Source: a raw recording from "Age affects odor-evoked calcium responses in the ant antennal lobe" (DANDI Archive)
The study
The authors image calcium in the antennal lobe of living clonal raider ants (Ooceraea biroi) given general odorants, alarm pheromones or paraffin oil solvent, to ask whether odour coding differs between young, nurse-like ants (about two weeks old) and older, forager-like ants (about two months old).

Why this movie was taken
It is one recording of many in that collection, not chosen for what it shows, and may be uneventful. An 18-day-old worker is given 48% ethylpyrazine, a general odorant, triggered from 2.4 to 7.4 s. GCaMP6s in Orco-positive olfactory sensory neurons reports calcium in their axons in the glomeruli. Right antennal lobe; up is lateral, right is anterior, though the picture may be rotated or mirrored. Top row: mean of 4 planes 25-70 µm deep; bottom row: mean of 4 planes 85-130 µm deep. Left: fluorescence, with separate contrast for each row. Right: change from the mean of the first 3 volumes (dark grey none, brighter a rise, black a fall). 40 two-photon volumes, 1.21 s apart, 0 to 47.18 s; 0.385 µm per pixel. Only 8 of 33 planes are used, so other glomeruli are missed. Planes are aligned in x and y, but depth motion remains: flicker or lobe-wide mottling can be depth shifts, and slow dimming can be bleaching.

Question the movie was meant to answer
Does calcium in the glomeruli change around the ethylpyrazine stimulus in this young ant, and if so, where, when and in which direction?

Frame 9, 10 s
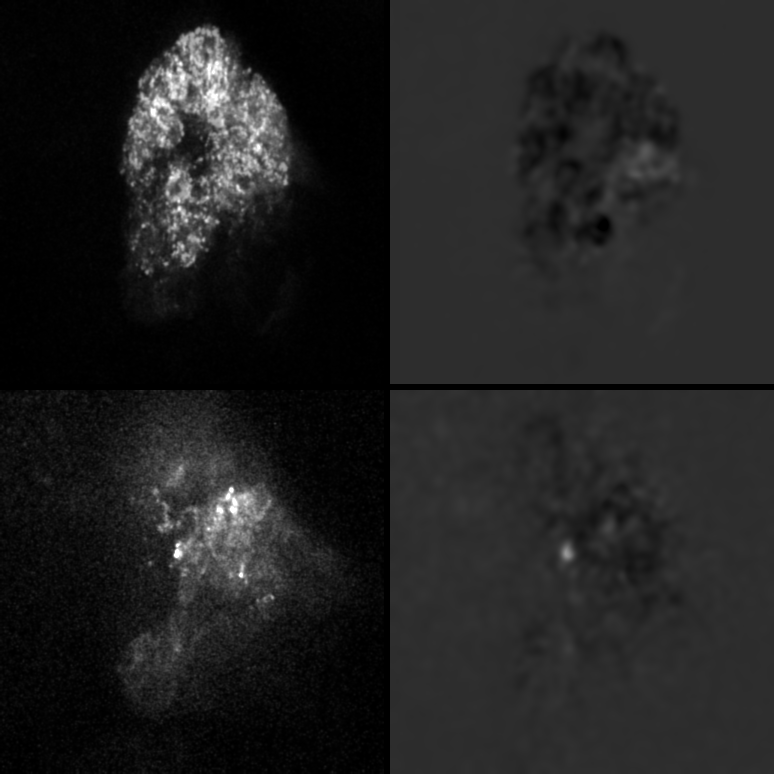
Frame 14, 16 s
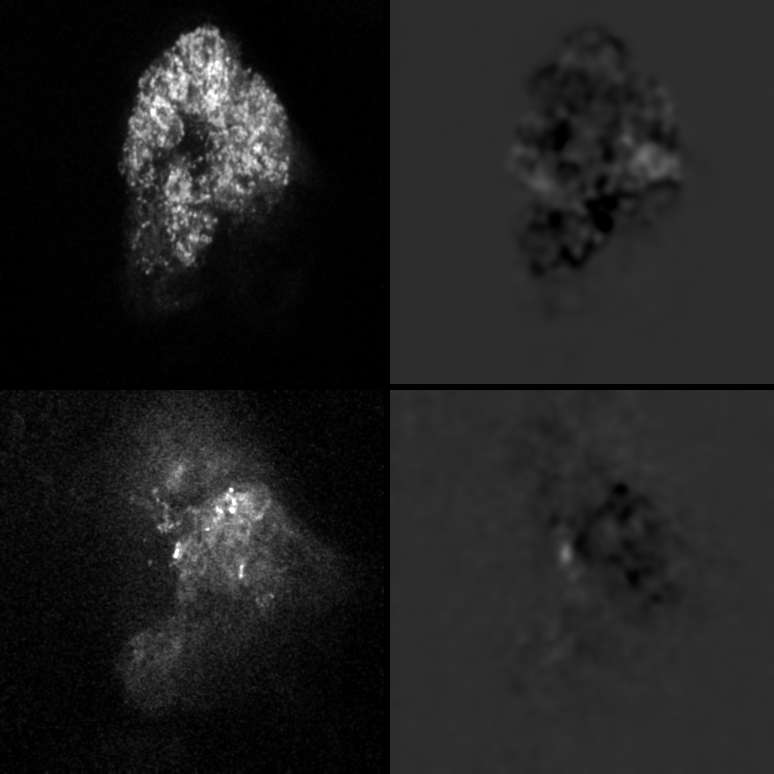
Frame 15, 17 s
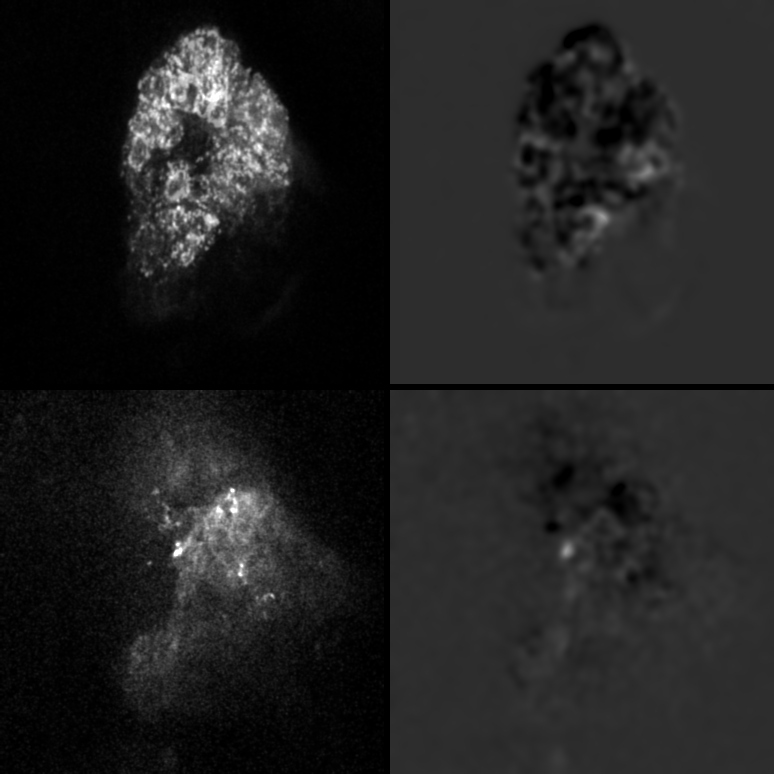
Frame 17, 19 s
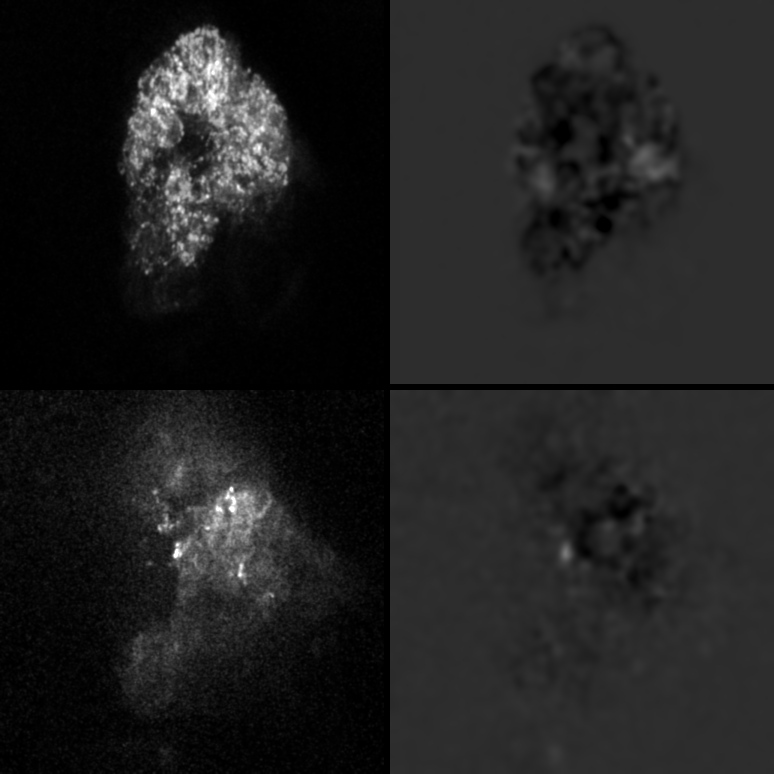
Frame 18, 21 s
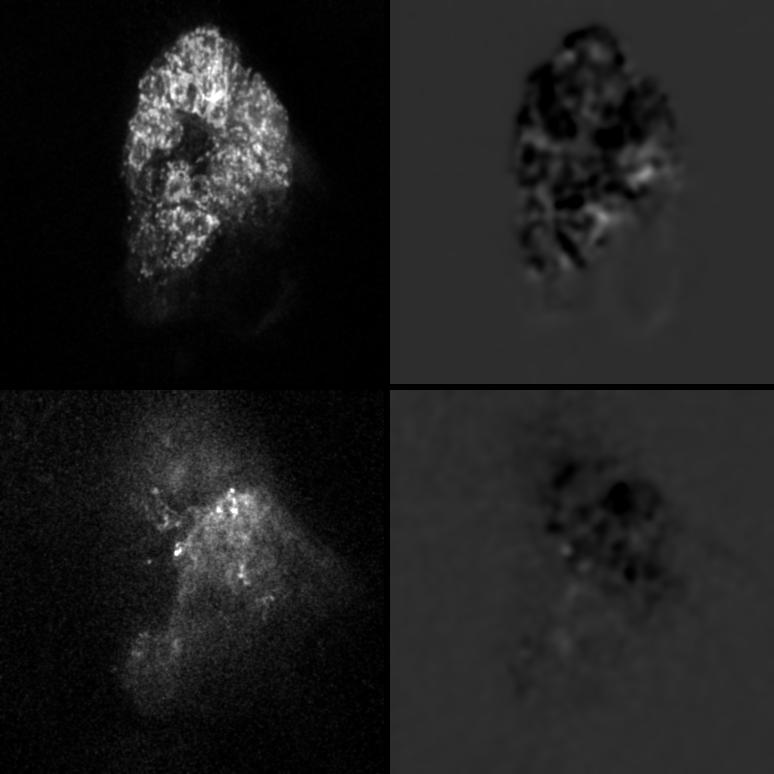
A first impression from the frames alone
Sensory axons gain calcium only after the ethylpyrazine pulse has ended, then hold it for about 15 s. Seen: no clear coherent patch is present through 8 s. At about 10 s a patch rises together within one volume, then stays raised through several depth jumps to about 25 s. The notes found the 10 s slice matched the 6 s slice elsewhere in the lobe. Known: GCaMP6s normally reports strong input within a fraction of a second and decays within seconds. Inference: odour arrives late and lingers, or these receptor neurons respond late and keep firing. An off-response remains possible. The lag after valve closure is the most informative unexplained timing in this movie.

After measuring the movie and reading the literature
Late, slow odour response is mostly ordinary here
One small region of a young ant's smell centre really does brighten about 8 to 10 seconds into both ethylpyrazine trials and fades slowly, but another ant's starts before the odour command ends, so this looks more like the study's usual delayed, slow response than a reaction to the odour stopping, although odour at the antenna was not measured.

A compact patch of sensory axons, probably one or two glomeruli at the anterior edge of the lobe, gains calcium around ethylpyrazine in 4 of 4 ethylpyrazine movies (3 ants), and not at that site in 2 of 2 movies without it. The cleanest evidence is within the ant: two ethylpyrazine trials rise 27% and 28% at the same place, and its 4-methyl-3-heptanone trial falls 7%. Matching each volume to an early volume of similar depth keeps the step: 2% at frame 8, 19% at frame 9. I infer an odour-linked response. One ant's repeat (rec_16042513) has an unstable baseline, and no same-ant solvent trial was available.

The timing is more qualified than the headline. In this ant the first clear volume does follow the nominal end of the trigger in both trials (9.7 and 8.5 s). It does so in 2 of 4 movies, from 1 of 3 ants; in rec_16036738 the patch is already 29% up at 6.0 s, during the trigger. Fits put the repeat's onset before 7.4 s in 43 of 45 discs, but the measured volume at 7.3 s is flat, so I rely on the volumes. The response fades slowly rather than holding for 15 s, and how much remains late depends on disc size and correction.

The source makes this timing unsurprising. Its Methods describe a 3 s delay before a 5 s odour flow, a baseline of frames 1-5 before responses are typically seen, and a peak window of 9.7-15.7 s. If the delay counts from the trigger, the rise falls inside the odour. The record's wording leaves that open.

A residue remains. In this ant a pheromone patch is clear 2-3 volumes earlier, which one shared delay does not explain. The fitted onsets overlap, however, and vial, odorant and glomerulus all differ. Odorant-specific arrival, receptor kinetics and an off-response cannot be separated without an odour sensor and varied pulse lengths. The deep spot should not be added to the case, because a similar one rises in paraffin oil.

Late and prolonged calcium is already known in fly receptor axons, and slow returns in ant projection neurons. The paper counts ethylpyrazine responses, but the text I read does not describe this time course; its figures were not available. What is seen is a real, repeatable rise. Its cause is untested, and an ordinary delayed odour response is the likeliest.

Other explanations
1. Off-response to odour ending: about 8%. For: first clear volume after nominal closure in 2 of 2 trials of this ant. Against: rec_16036738 responds during the trigger at a similar site (homology from position only), and actual odour end is unknown.

2. Slow receptor or peri-receptor kinetics with prompt delivery: about 10%. For: 2-3 volumes later than the pheromone patch in the same ant. Against: fitted onsets overlap; odorant, vial and glomerulus all differ; the fast case in rec_16036738.

3. Depth motion or analysis artefact: about 4% for the main patch. Against: depth matching, same-ant repeat, 0 of 2 non-ethylpyrazine movies. For: other windows in a movie can rise this much or more: 0.5% of windows in the repeat (other responding regions included), and a maximum of 0.58 in the pheromone movie, which also has moving edges. rec_16042513 is the least safe.

4. Airflow, valve or solvent response: about 8% for the shallow patch. Against: absent at the site in paraffin oil and in same-ant pheromone. For: a DEEP spot rises in the paraffin-oil ant (fitted onset 8.5 s, peak about 50%) much like the deep spot in the main movie (8.2 s); and the solvent ant is older and a different animal.

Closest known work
NEAREST: PMC11265976 (opened), the same recordings. Same: analysis windows built around late peaks, ethylpyrazine responses counted. Left as new: only the description of this patch's time course and its roughly 2-3 volume lag behind a pheromone patch in one ant, which is not firmly measured.

PMC5960692, Luedke 2018 (opened): Drosophila receptor axons, 10 s odours; median 25% on, 44% off, 27% prolonged. Same: axonal calcium can outlast the odour or begin after it. Differs: fly, and a 20 s recording within which most positive responses returned to baseline.

PMC2841603, Camponotus calcium imaging (opened in passages): some maxima several hundred ms after the end of a 1 s odour, slow return over several seconds, some prolonged tonic responses. Differs: projection neurons, shorter odour, shorter times.

PMC6581506 (opened in passages): Drosophila receptor-axon calcium stays sustained during long odours while firing adapts. Differs: sustained during the odour.

PMC3499765 (opened in passages): latency differs by receptor type with a sensor-checked stimulus. Differs: spikes, flies, much shorter lags.

PMC11449909, PMC12758820 (search results only): stimulus-duration encoding, and odorant-dependent delivery. The authors' 2023 study (PMC10334690, id from memory) was not in the collection.

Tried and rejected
Depth artefact: rejected for the main patch by depth matching and whole-lobe windows. Saturation: 0.3% of samples in the patch. Whole-lobe brightening: the shallow-lobe mean falls about 12% over the clip.

Could projection, averaging or excerpting have made it? Each row averages 4 of 33 planes, 15 um apart, aligned only in x and y. That can merge neighbouring glomeruli, miss earlier responders between planes, dilute a small early rise below detection and blur onset by a volume. It cannot readily create a patch at the same place in two trials that is missing at matched depth before 8 s and in the same ant's pheromone trial. All 40 volumes are present. My measurements use the intensity panel (8-bit, gamma inverted), not the compressed change panel.

Rejected or corrected: a precise onset from one disc (a check shows 7.1-8.5 s); a 2-4 s fitted lag behind the pheromone (a check shows overlap); my earlier statement that no repeat starts after 7.4 s (the same-ant repeat does by first clear volume); the deep spot as support (a similar one appears in paraffin oil). Patch positions in other ants were chosen from their own response maps, which favours finding a rise.

